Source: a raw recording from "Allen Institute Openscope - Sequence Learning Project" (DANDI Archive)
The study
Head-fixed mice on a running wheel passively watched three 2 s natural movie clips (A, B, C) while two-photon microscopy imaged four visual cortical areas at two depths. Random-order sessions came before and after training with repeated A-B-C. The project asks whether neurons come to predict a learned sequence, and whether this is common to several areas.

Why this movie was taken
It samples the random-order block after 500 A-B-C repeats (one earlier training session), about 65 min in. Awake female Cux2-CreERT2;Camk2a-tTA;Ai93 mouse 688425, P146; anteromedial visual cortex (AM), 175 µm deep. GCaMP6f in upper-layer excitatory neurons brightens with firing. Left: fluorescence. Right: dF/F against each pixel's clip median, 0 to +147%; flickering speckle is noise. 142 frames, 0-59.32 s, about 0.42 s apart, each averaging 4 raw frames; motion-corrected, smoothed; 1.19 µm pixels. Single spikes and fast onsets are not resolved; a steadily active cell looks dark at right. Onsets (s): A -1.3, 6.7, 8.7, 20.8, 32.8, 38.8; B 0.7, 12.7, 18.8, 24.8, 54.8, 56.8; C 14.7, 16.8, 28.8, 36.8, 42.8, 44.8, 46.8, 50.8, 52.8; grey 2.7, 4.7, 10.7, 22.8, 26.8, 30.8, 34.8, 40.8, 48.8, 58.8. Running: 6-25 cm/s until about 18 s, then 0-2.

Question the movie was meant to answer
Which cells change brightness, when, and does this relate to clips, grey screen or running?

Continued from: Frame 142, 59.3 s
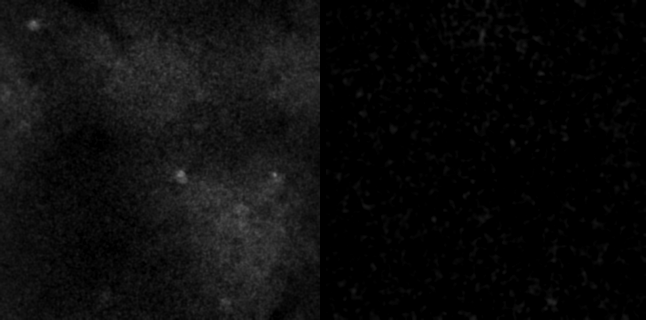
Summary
Upper-layer excitatory neurons in AM fired sparsely. Each burst let calcium in, brightening GCaMP6f, and the cells then dimmed as calcium was cleared. Different small groups took turns over a mostly quiet network, and several took their turn at a fixed moment of one clip.

An upper-right cell fired 0.7-1.3 s into all six As, often followed by its neighbour at about 1.5-1.8 s. In B, a lower left-margin cell (0.6-1.0 s), a left-margin cell (0.9-1.4 s) and a ring-shaped cell (1.4-1.8 s) fired in that order, strongly at first and weakly later. In C, a soma below the ring cell fired at about 0.5 s and one below and right of the central neuron at 1.1 s, each in some showings.

The central neuron dominated without following any clip. Its arbor filled at 3.8, 10.5, 24.0, 40.8-42.9 and 49.2-49.6 s, in clips and grey, running or nearly at rest. Such filling fits burst firing that invades the dendrites. The upper-left neuron fired similar bursts around 12.6-13.0 and 21.5-22.3 s. At 49.2 s several cells fired together just after C gave way to grey; activity then fell until the end.

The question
Largely answered. Some cells follow the clips: the upper-right cell prefers A (six of six, nothing above noise elsewhere); the lower left-margin cell responds in all six Bs, sometimes barely, the left-margin cell clearly in four, the ring cell in three; at least two cells fire only or mainly in C. In a recording of the same field two days later, with A-B-C in fixed order and the mouse at rest, cells at these positions were active in the same clips at similar delays. A small soma above the central neuron prefers grey. The central, upper-left and bottom cells show no reliable link. Running is not required for clip responses (20.2, 33.7 s) or for bursting (24.0, 49.2 s). No learned prediction is visible, and one training stage cannot test learning.

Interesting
1. *Dendrites empty before somata.* Thin branches of the central neuron went dark within a frame while its soma stayed bright (24.8, 50.1 s). Faster extrusion from high-surface branches is likely, as in smaller neocortical compartments in slices [PMC2034355]; weak continued spiking could contribute. Fast imaging with simultaneous patch recording would separate these.

2. *A grey-active soma.* The small soma was active in eight of nine complete greys, usually rising 0.4-1.2 s in, and its activity did not begin in any clip. The central neuron joined it in some. It missed 10.7 s, during running. This could be a delayed offset response, a response to the blank screen or release from suppression. Varied grey lengths and luminance-matched blanks, with pupil tracking, would test it.

3. *Waning B responses.* The left-margin and ring cells declined through the minute. Running and elapsed time are confounded here, but both responded to B at rest two days later, so stillness alone is not enough. Adaptation or drifting gain is plausible: in V1, movie responses keep their timing while their gain varies over weeks [PMC8397750]. Interleaving running and resting B trials over a session would separate these.

